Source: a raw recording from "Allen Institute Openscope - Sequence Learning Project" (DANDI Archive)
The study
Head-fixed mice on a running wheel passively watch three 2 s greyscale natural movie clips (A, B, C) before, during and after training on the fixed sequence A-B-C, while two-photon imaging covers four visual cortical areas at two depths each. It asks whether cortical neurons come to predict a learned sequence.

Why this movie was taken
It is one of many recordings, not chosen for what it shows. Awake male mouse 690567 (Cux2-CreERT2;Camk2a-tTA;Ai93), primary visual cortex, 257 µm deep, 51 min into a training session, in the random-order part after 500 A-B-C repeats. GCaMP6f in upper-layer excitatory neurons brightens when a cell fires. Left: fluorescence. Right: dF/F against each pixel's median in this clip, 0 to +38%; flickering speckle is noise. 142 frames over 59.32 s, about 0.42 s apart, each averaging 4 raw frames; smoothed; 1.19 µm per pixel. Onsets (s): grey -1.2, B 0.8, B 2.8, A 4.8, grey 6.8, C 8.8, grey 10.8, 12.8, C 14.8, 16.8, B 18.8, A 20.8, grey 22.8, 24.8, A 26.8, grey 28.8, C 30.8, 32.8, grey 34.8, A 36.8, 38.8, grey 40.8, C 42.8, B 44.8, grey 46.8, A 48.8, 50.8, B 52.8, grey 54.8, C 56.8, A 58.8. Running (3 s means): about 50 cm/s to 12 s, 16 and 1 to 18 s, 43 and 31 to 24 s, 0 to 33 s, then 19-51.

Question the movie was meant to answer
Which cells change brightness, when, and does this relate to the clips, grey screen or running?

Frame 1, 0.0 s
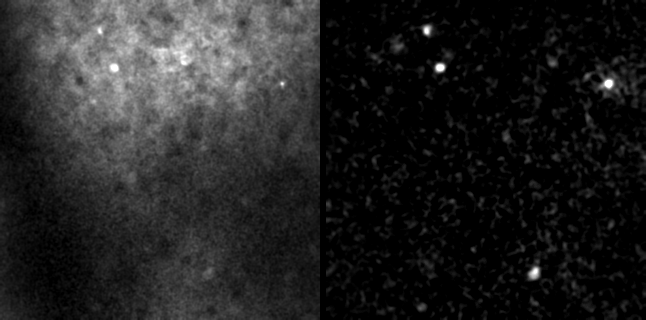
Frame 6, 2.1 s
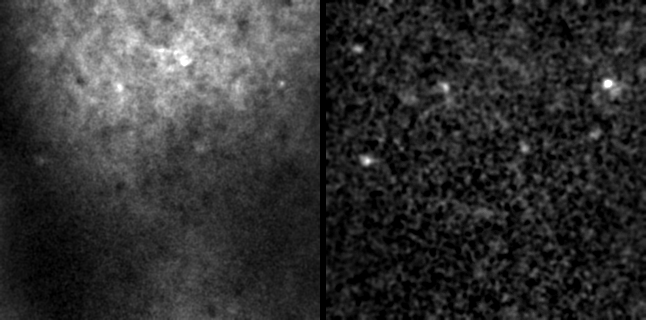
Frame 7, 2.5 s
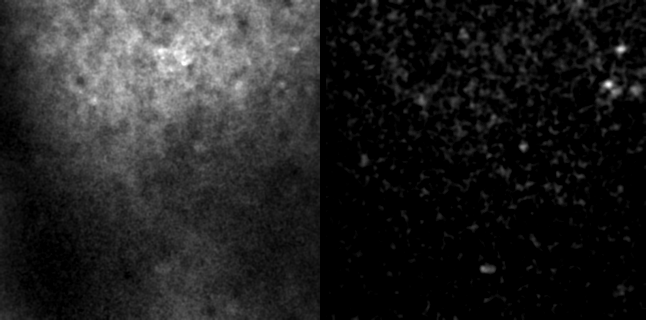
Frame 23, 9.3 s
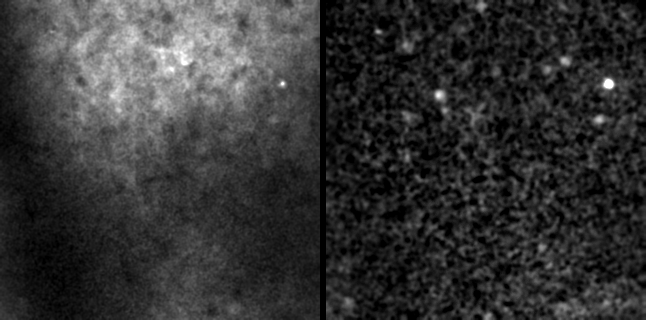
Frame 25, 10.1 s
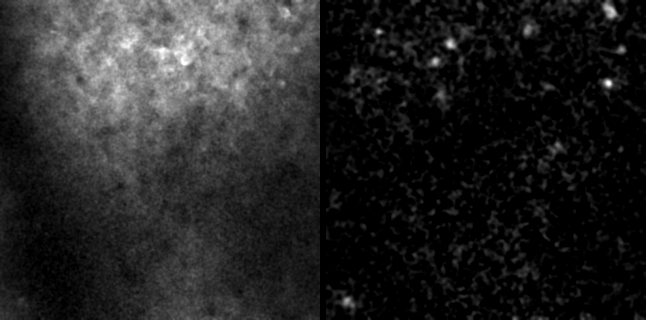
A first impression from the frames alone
A neuron that fires in every grey period, with a run of three weak ones. Seen: this cell rises in all 11 grey periods and only weakly outside them, apart from fading bursts. The three weak responses are consecutive (greys at 28.8, 34.8 and 40.8 s), with strong ones before (8.4, 11.4-14.3, 24-25 s) and after (48.8, 55.5 s). The weak run covers rest and resumed running, and earlier strong firing occurred both during fast running and while stopping, so instantaneous speed does not explain it. Inference: a grey or clip-offset response scaled by a slower variable such as arousal or adaptation, or release from clip-driven suppression. A clip-suppressed cell that marks the blank this reliably is uncommon among sparse upper-layer neurons.

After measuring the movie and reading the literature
A neuron that fires on blank screens
One neuron in a mouse's visual cortex lit up in all 11 blank-screen periods of a one-minute clip and hardly at all during the film clips; three days earlier its only three bursts were again in blank periods, but whether running or alertness sets how strongly it responds is not settled.

One neuron prefers blank screens; what sets the strength of its response remains open. The test that matters for running, within a session, is null: in this clip 10 of 10 running greys and the single rest grey all reach 15%, and in 15460 2 of 7 against 0 of 4 do (p = 0.38). My pooled count of 12 of 17 against 1 of 9 therefore mostly compares sessions.

What is seen is solid. The cell is active in 11 of 11 greys, above 3 SD in 36 of 51 grey frames and 5 of 91 clip frames, and ranks first of 34 cells at shuffle p = 0.0002. One of the 11 is a decaying tail. Drift, bleaching, neuropil, averaging and baseline choice do not create it. The weak greys peak at 18-24%, the others at 40-56%, but a weak run of three has p about 0.055.

The same tissue registers in two other sessions of this mouse. Three days earlier the cell had three events, all in grey and all while the mouse ran, yet most greys, running ones included, brought little. Its shuffle test there is only p = 0.056. Four days later, with the mouse still, it was silent, though a 10% response would have been found. Most matched cells were quiet there too (7 of 29 active), so general quiet or drift could explain that.

The reader was right that current speed is a poor predictor (rho 0.27). Running averaged over 6-12 s does better (0.64-0.71), and session-stratified permutation gives p = 0.009-0.045 for those windows. That test ignores slow autocorrelation; joint circular shifts give p = 0.065-0.21. I put slow running or arousal at about 40%. Preceding clip and grey adaptation fit poorly. Luminance in the receptive field, pupil and mechanism are untested.

Blank-preferring cells are known. PMC12094227 describes stimulus-off clusters in mouse visual cortex that include pyramidal cells, rise in grey, shut off at image onset, ignore image identity, and are tied to running and pupil, though their dynamics held at high and low speed. PMC5030095 and PMC5946730 cover running under grey screen. What is left as new is small: one Cux2 cell with the preference in two sessions three days apart. No source paper was found. Observation confirmed, interpretation partly supported: grey response yes, slow scaling suggestive only. The full public sessions with pupil data would decide it.

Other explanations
Rivals overlap, so these do not sum to 1.

Strength varies by drift or chance, unrelated to running: 45%, as likely as running. The weak run alone is p about 0.055, the within-session tests are null, and only 7 of 29 matched cells of this clip were active in 15508, so silence there is not special to grey cells.

Local luminance or ON/OFF drive at the receptive field: 30%, not excluded; no receptive-field or luminance data. A response held through 4 s of grey at 10.8-14.8 s argues against a pure transient.

Clip-offset response: 10%, same argument against.

Adaptation to grey: 10%. A 2 s gap gives strong at 10.8 s and weak at 28.8 s; a 4 s gap gives weak at 40.8 s and 40% at 46.8 s; grey fraction over 12 s rho -0.28, p = 0.43.

Preceding clip: unlikely as the main cause; after A the four peaks are 47, 53, 18 and 23%.

Whole-population loss at rest: mean 3.8 running against 3.2 at rest here, 3.5 against 2.9 in 15460, so only a small general drop. The apparent contrast between grey-preferring and clip-preferring groups is circular: cells were chosen on the same data, with 3 grey-preferring cells per movie and one rest grey here.

Artefact: under 2%. Processing could not create it: each frame averages 4 raw frames (0.42 s), shorter than the 2 s periods, so averaging blurs latency but not grey selectivity; the median baseline is constant per pixel and the result stands under other baselines and neuropil factors. It is a single plane, not a projection, and out-of-plane neuropil is subtracted. Excerpting matters: one minute of a 20-minute block cannot tell slow state from chance.

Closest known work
PMC12094227 (opened): nearest. Mouse visual cortex spikes in a change-detection task. Clusters 4 and 5 are suppressed by images and active in grey intervals (step-like, or ramping then rapidly inactivating), do not distinguish images, include pyramidal cells, and in spontaneous activity are 'more strongly modulated by ... running velocity and pupil diameter'. Same: blank-preferring cell, slow rise, quick shut-off, no evident clip preference. Differs: electrophysiology, 250 ms images, and its cluster dynamics held at high and low running speed. Left as new: one imaged Cux2 upper-layer cell, showing the preference in two sessions three days apart.

PMC5030095 (opened at passages): running raises excitatory activity under grey screen (median LMI 0.17); no grey-preferring class in the passages read.

PMC5946730 (opened at passages): layer 2/3 pyramidal grey-screen activity correlates weakly and diversely with speed; 35% significant either way.

PMC13082715 (opened at passages): running changes gain by stimulus within a cell; not about blanks.

PMC5289925 (opened; no relevant passage found): abstract reports mostly stable locomotion modulation over 14 days.

PMC6242985 (opened; no passage on suppressed-by-contrast cells). PMC6948932 not available.

PMC8397750 (abstract only): natural-movie responses change gain across weeks; supports the drift rival.

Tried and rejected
Pooled running count as evidence of gating: withdrawn; it is a between-session difference. Weak run as significant alone: rejected. Running correlation within one clip: p 0.15-0.45 after circular shifts over 20 shifts; joint p 0.065-0.21. 15508 silence as specific evidence: downgraded, although a 10% response would have been found; that spot has 1 grey and 5 clip frames just over 3 SD, maximum about 8%. Preceding clip, recent grey and order in the clip (rho -0.48, p 0.13): no clear effect. Second cell (y=255, x=257) as support for gating: weak. Its grey preference recurs (p 0.0004, then 0.029), but peaks in this clip are 3-38% in ten running greys and 6% in one rest grey; in 15460 they are 2-37% in seven and 2-11% in four. Third grey-preferring cell (y=48, x=39; p = 0.035): inactive in both other sessions. Grey-preferring cells as a running-gated class in other mice: not established; 15396 averages 9.2 running and 5.7 at rest but differs cell by cell, 15328 has one near-rest grey.

